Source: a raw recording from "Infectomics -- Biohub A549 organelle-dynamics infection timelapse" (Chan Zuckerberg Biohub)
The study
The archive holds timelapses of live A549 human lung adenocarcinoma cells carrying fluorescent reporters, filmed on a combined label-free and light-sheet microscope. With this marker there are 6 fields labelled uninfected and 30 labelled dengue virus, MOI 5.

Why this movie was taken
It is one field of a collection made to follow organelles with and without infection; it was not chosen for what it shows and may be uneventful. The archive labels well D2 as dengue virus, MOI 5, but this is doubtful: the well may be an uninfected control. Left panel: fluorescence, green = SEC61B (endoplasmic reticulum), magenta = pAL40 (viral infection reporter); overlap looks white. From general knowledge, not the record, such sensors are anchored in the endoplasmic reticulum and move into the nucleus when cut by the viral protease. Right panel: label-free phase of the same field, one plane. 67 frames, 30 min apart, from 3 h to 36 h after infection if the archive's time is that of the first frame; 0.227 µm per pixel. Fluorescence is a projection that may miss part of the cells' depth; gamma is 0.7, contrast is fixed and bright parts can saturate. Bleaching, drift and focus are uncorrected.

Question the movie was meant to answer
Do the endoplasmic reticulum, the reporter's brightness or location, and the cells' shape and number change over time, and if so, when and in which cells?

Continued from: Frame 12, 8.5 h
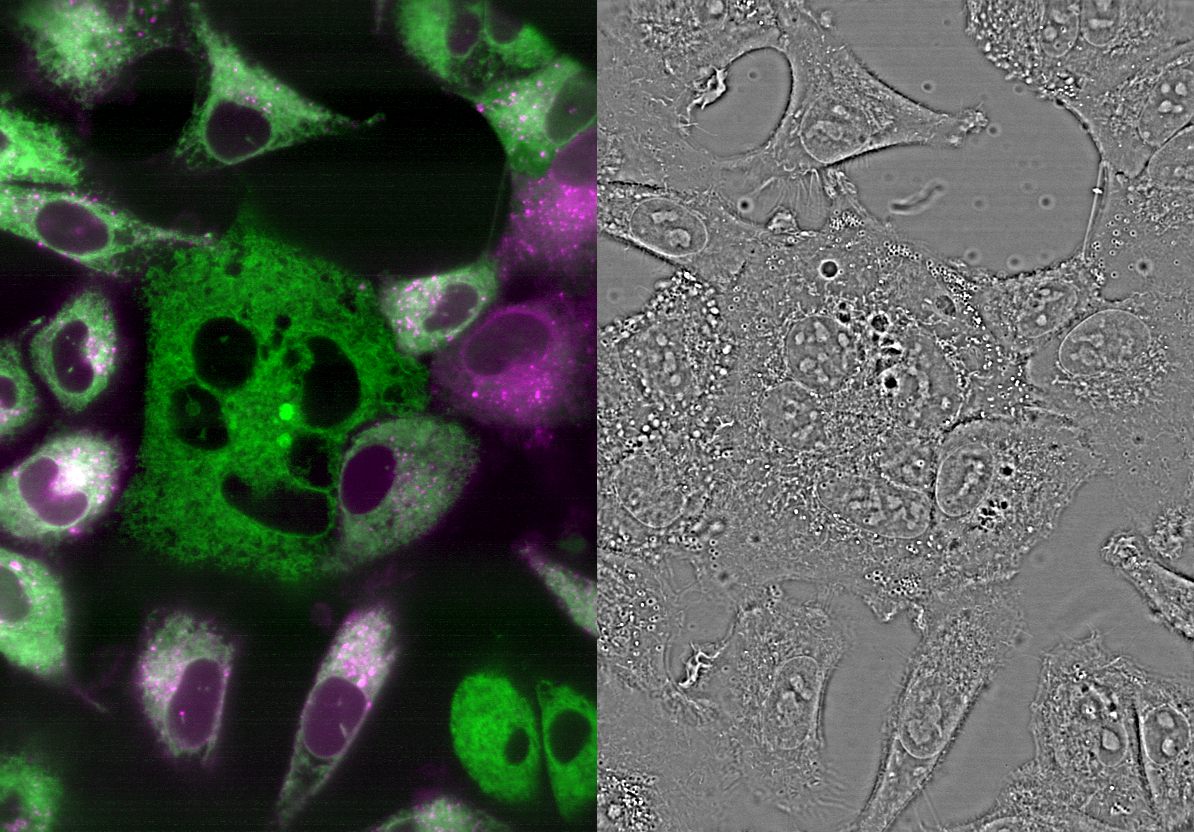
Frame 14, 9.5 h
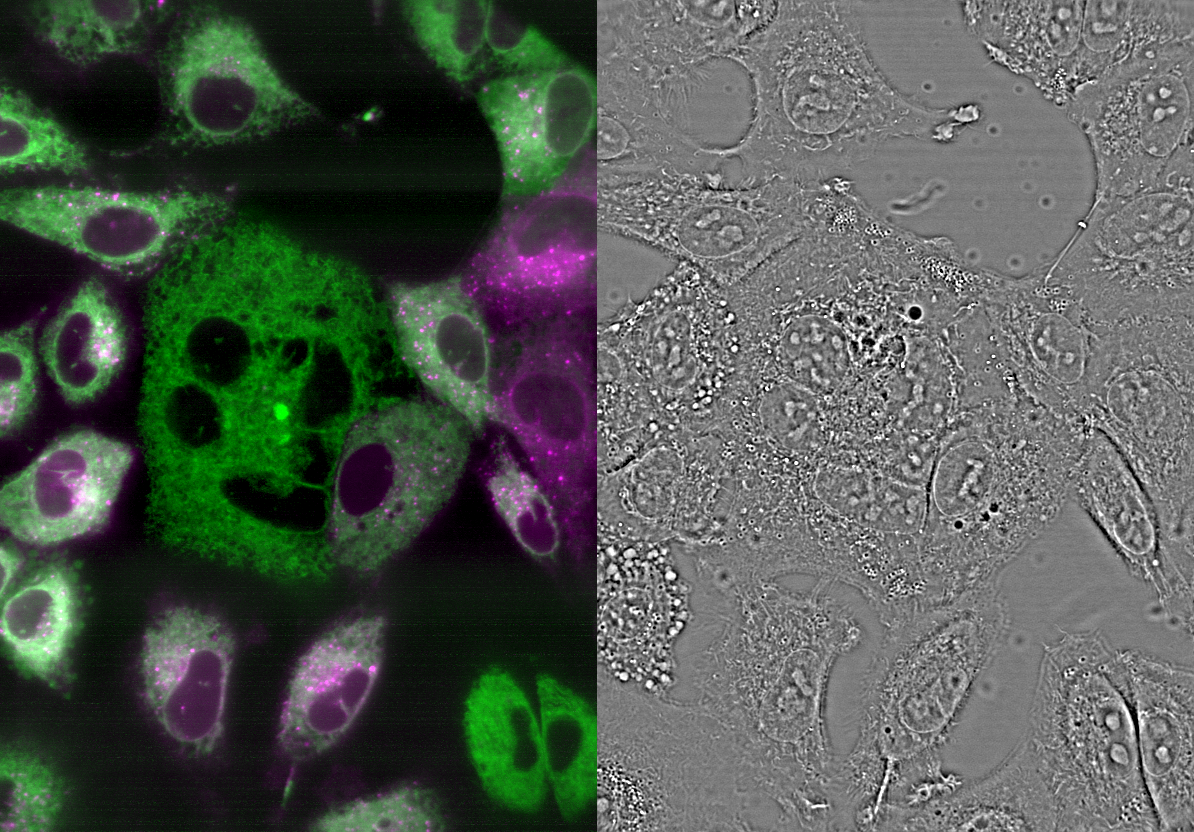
The cell at the field's lower left edge probably divided. It is spread at 8.5 h, rounded and heavily blebbed at 9.0 h, then by 9.5 h respreads around an ER-outlined nucleus, with a second profile beside it. This repeats the upper-right sequence, though chromosome separation was again not seen and a transient contraction remains possible.

The pAL40-bright cell between it and the triangular cell may be preparing to divide. Its bright perinuclear clump, rich in both ER and pAL40, shrinks as its deeply notched nucleus fills out at 9.0 h; by 9.5 h ER folds cross the nucleus. The triangular cell's nucleus stays indented by its own pAL40 puncta.

The syncytium withdraws its pointed protrusion as the cell above pulls free; that cell's rear tail thins to a strand ending in a marker-bearing blob. One SEC61B globule fades. Thin ER strands now cross the spaces around the right-hand nuclei, probably membrane squeezed between nuclei and vacuoles. The lower daughter elongates between its neighbours, while its beaded thread persists.

No nucleus shows a convincing pAL40 rise.

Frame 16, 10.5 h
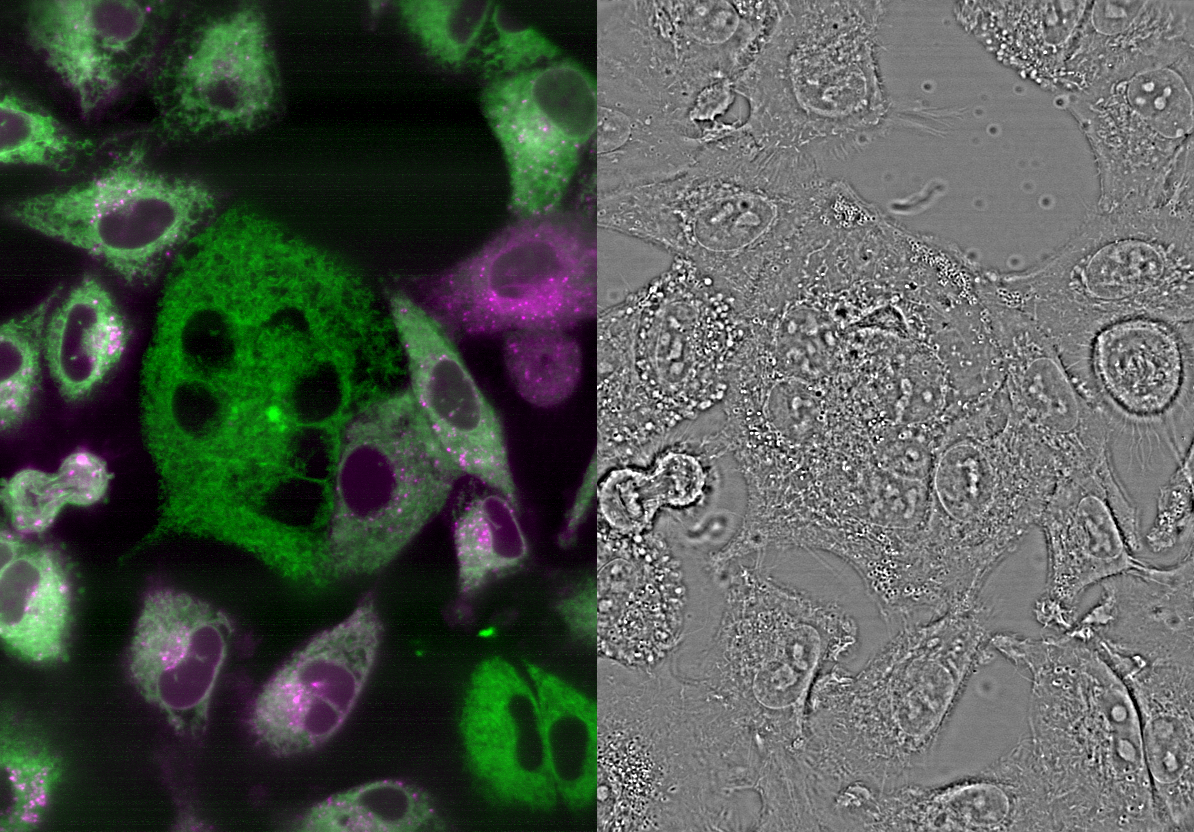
Two cells are in division, the clearest mitotic evidence so far. The pAL40-bright cell just below the triangular cell, still spread at 10.0 h with ER folds dividing its nucleus into two profiles, is now a refractile dumbbell whose narrow waist fits a late cleavage furrow. The folds seen an hour and half an hour earlier were therefore probably envelope changes of mitotic entry. SEC61B and pAL40 occupy both halves, so each presumptive daughter inherits ER and reporter. The pAL40-rich cell at the right edge had an interphase nucleus at 10.0 h and is now a smooth ball tethered by retraction fibres, as in mitotic rounding. Its reporter now spreads through the former nuclear area, which envelope breakdown would explain without viral cleavage. The triangular cell itself stays in interphase.

In the syncytium, the broad lower ER-poor space shrinks to a smaller profile as ER moves over it, while dark vesicles in phase merge or collapse into an irregular vacuole. Its lower margin draws into a concave arc, leaving a tail. The beaded thread is no longer visible, consistent with abscission, which was not seen directly. No interphase nucleus shows a convincing pAL40 rise.

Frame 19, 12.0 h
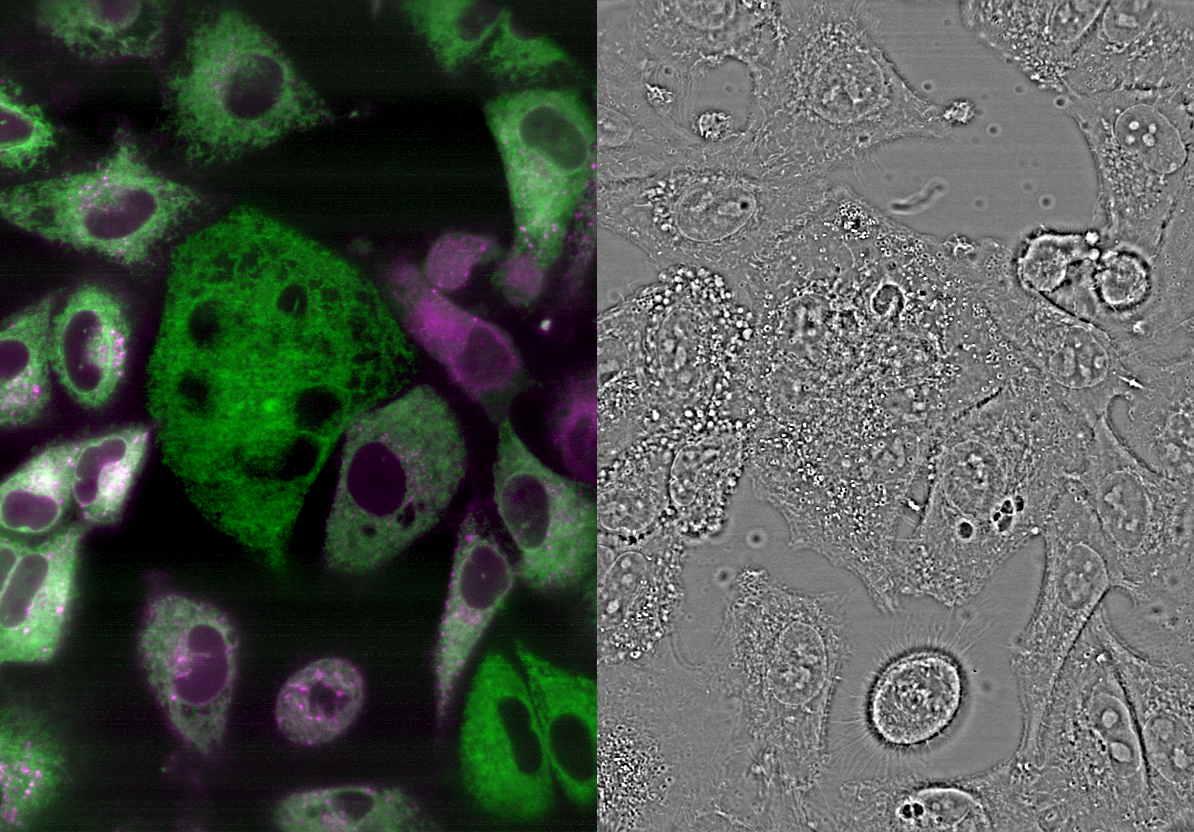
Mitosis dominates this interval. The dumbbell left of the syncytium is confirmed as dividing: by 11.0 h it has become two daughters with ER-outlined nuclei, which then flatten side by side and keep pAL40 mostly cytoplasmic. The right-edge ball respreads around an excluded nucleus by 11.0 h, so its earlier reporter fill was reversible, as mitosis predicts and lasting cleavage does not; its sister may lie at the edge. The pAL40-rich cell above it contracts and loses its nuclear outline at 11.5 h, then becomes two refractile, blebbed bodies at 12.0 h, probably daughters. The spindle-shaped cell below the syncytium rounds abruptly between 11.5 and 12.0 h; the irregular ER-free centre is probably its chromosomes.

The syncytium's upper lamella opens into a coarser ER mesh, while ER covers more of its nuclei and its globule fades. The punctate neighbour separates from it and gains ER-free holes matching dark phase bodies, probably vacuoles. No interphase nucleus shows a convincing pAL40 rise.

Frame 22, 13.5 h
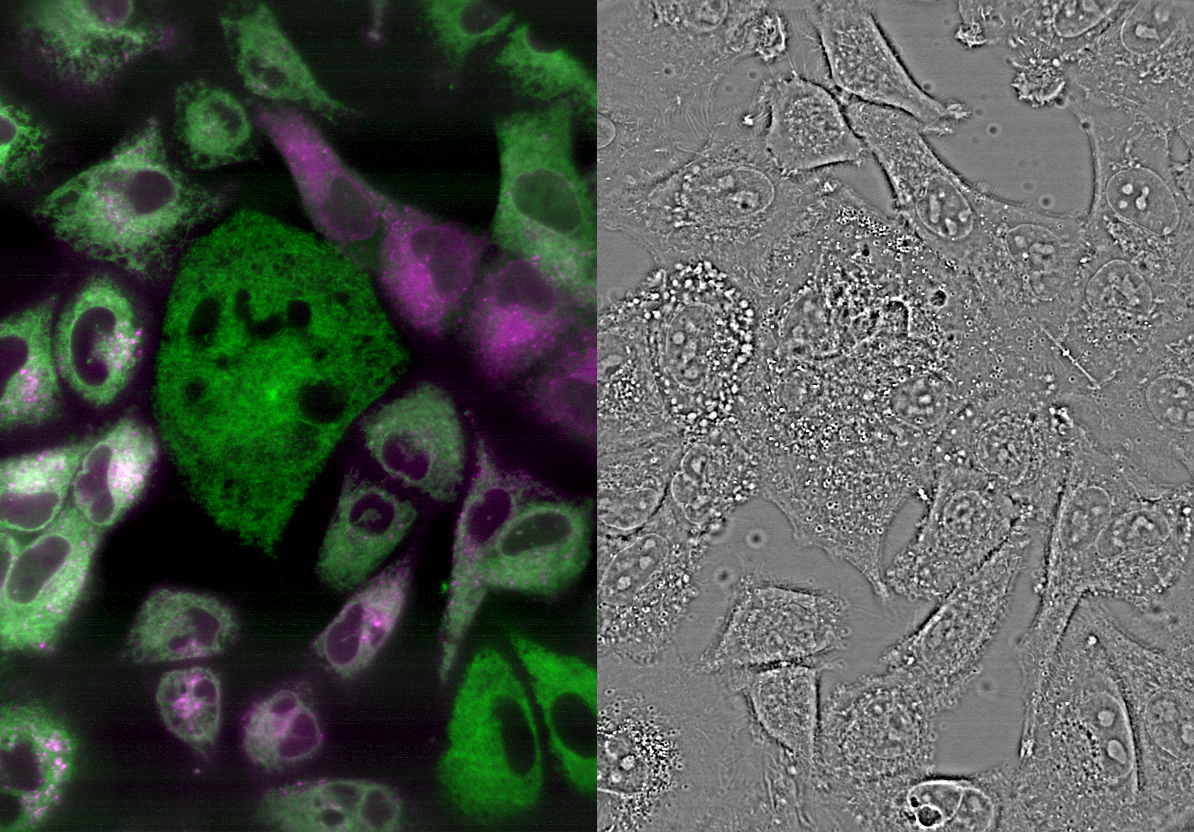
Mitosis sweeps through the cells around the syncytium, so this population is still cycling. The rounded spindle-shaped cell has split into two by 12.5 h, confirming its division, while the pAL40-rich pair respreads around excluded nuclei. The punctate neighbour loses its nuclear outline by 12.5 h, becomes two rounded bodies at 13.0 h and two respreading daughters by 13.5 h. The cell above the syncytium and the one below and to its left both round by 13.0 h and are paired daughters by 13.5 h. Several new nuclei are lobed or ring-like, probably because envelopes re-formed around ER or uneven chromatin. All remain poorer in pAL40 than the cytoplasm, so cleavage is unsupported.

The syncytium does not round. Its upper ER mesh becomes finer, and ER covers the lower right nucleus. The upper right ER-free profile elongates, then gives way to a winding space and a separate round one, probably vacuoles, matching phase. Its globule persists, so the earlier fading was temporary.

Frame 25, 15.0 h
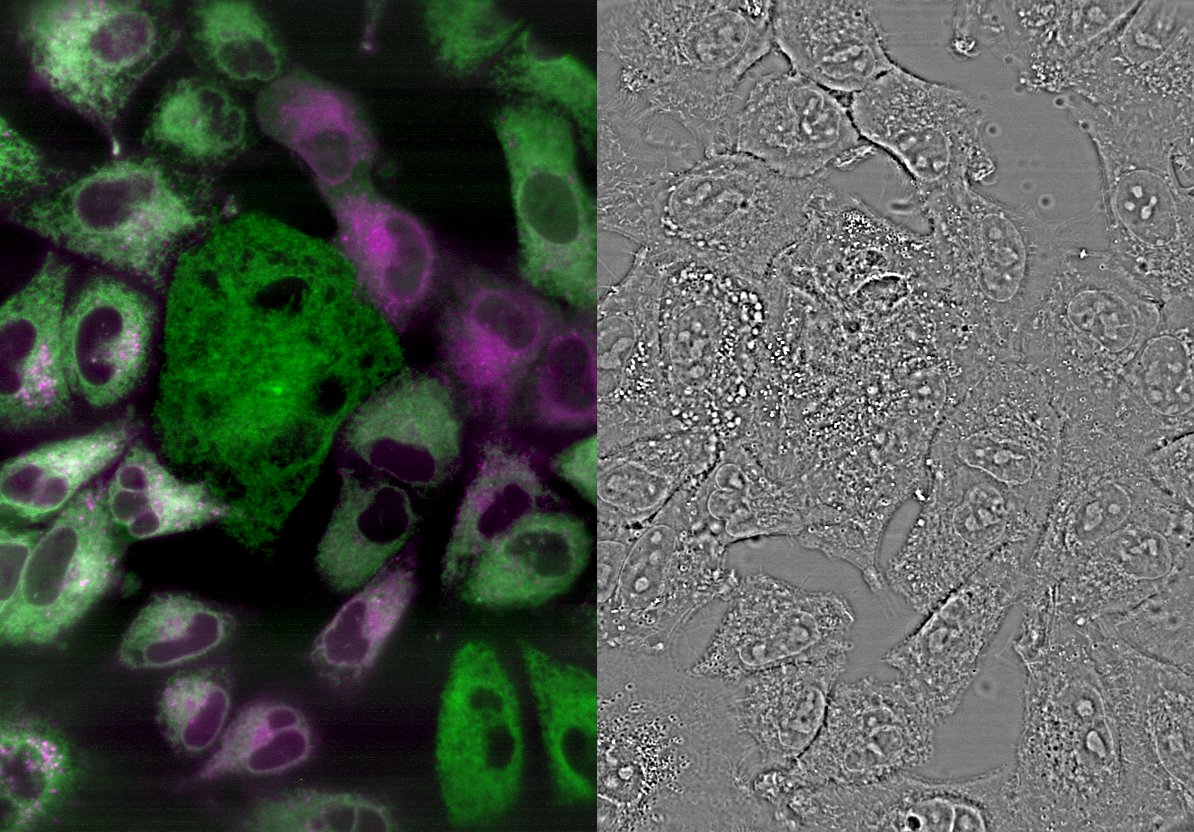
The recent daughters are completing their return to interphase, and no cell newly rounds, so the burst of division has paused. In the pair below and to the right of the syncytium, the ring-like nuclei lose their ER-bearing centres between 14.0 and 14.5 h and become broader and smoother, supporting membrane trapped or folded during envelope re-formation. The pair farther below shows similar smoothing, but one daughter left of the syncytium becomes more lobed while extending a lamella toward it, so recovery is uneven.

In the syncytium, the winding ER-free space joins its round neighbour by 14.0 h, condenses by 14.5 h, then narrows to an oval crossed by ER strands. Vacuole fusion followed by shrinkage, or ER sliding over them, would fit. ER also veils the upper left nucleus, while the lower margin opens into a coarser mesh. Its globule persists.

The pAL40-rich cell above pulls in its long body, and a cell at the lower right retracts its tail. Daughter nuclei keep a low, even pAL40 signal below the cytoplasm's, so cleavage remains unsupported.

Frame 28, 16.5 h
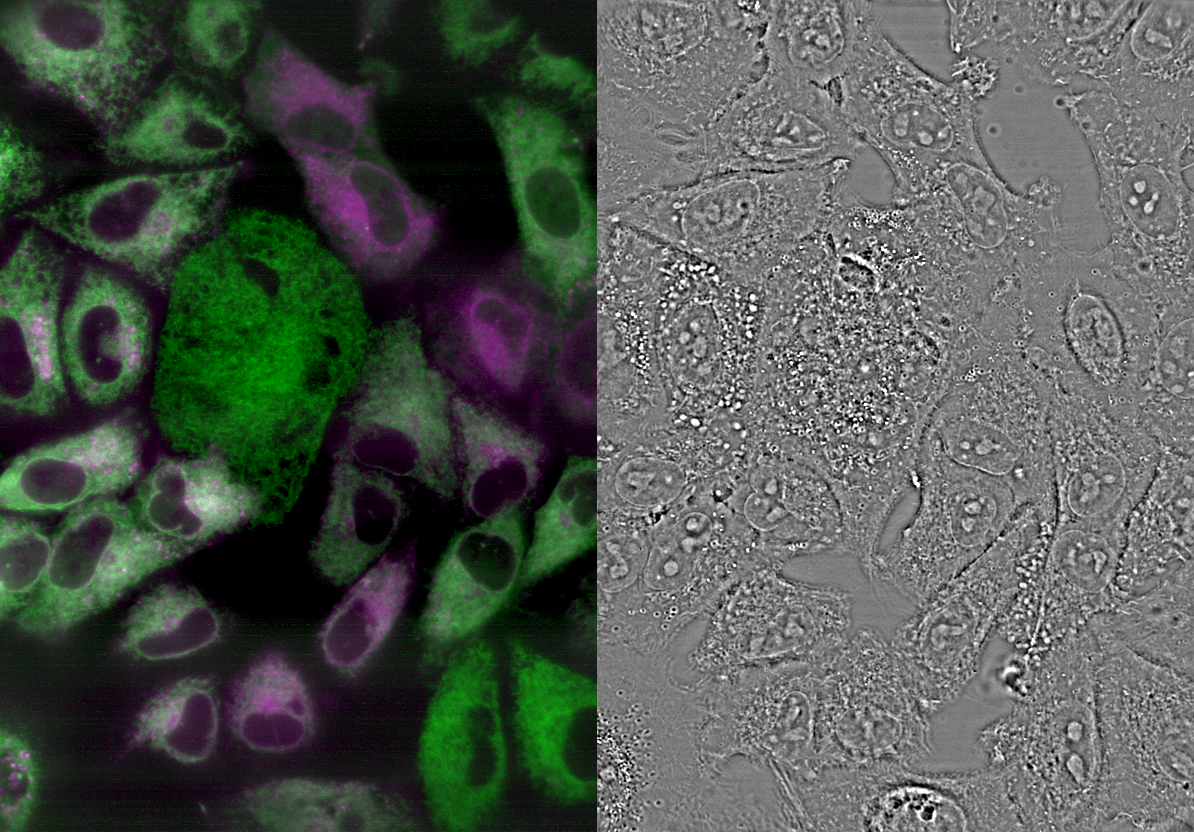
The syncytium is contracting into a more compact shape, with no sign of mitotic rounding. Its right-hand corner pulls in and its ER looks denser and finer, veiling nearly all the nuclei, while granules crowd the centre in phase. Thicker cytoplasm would stack ER in the projection, so this need not mean more membrane or viral remodelling. The upper ER-free space narrows and the round one on the right gives way to small irregular pockets, probably vacuoles shrinking or being covered. The long-lived globule is lost by 16.0 h.

The neighbouring daughter fills the vacated edge, turning its rounded front into a pointed lamella. Below, nuclear recovery continues: the spindle-shaped cell's nucleus smooths to an oval, and the small lobe in one daughter of the lowest pair shrinks beside the main nucleus. The daughter left of the syncytium stays lobed, so its defect is more lasting.

In the daughters, pAL40 gathers beside nuclei, perhaps around the centrosome or Golgi, but does not fill them: cleavage remains unsupported.

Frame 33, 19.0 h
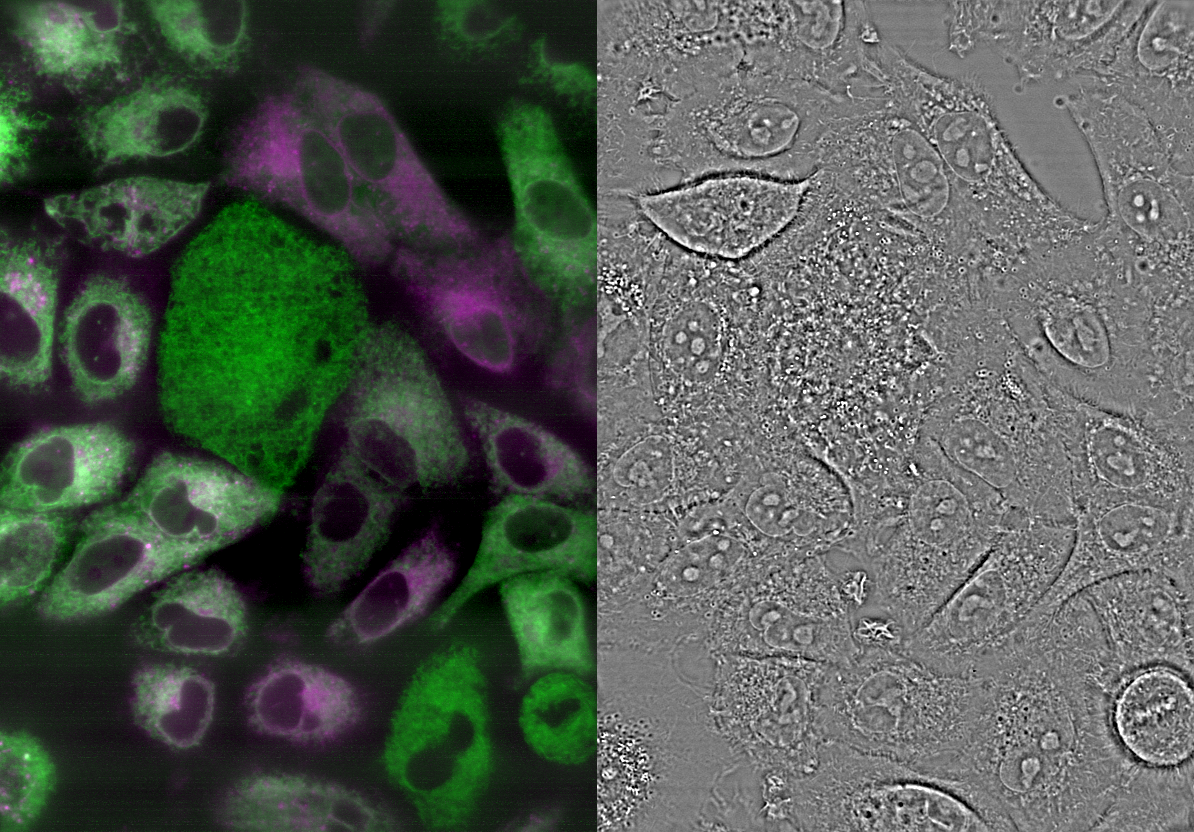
Division has resumed among the syncytium's neighbours. The strongly SEC61B-positive cell at the lower right edge, still spread at 18.5 h, is a ball by 19.0 h, with a chromosome plate in phase matching an ER-free bar: ER is excluded from the spindle region, as in metaphase. The cell just above it has probably divided first: ER folds cross its nucleus at 17.5 to 18.0 h, it rounds with ER over the nuclear area at 18.5 h, and at 19.0 h a respread cell shows a re-outlined nucleus, its sister presumably outside the field. A top-left cell rounds on retraction fibres at 17.0 h and respreads by 18.0 h, probably another division, though a sister is not clear. The triangular cell above and to the left of the syncytium loses nuclear contrast by 18.5 h, then contracts into a thick, refractile body with patchy ER. Mitotic entry is possible, but so is stress.

The syncytium remains compact and unrounded. ER closes over its upper space by 18.0 h, while a small right-hand pocket persists beside a new elongated one, consistent with vacuoles being covered and uncovered.

One nucleus left of the syncytium becomes indented, while its neighbour stays lobed. No interphase nucleus fills with pAL40, so cleavage remains unsupported.

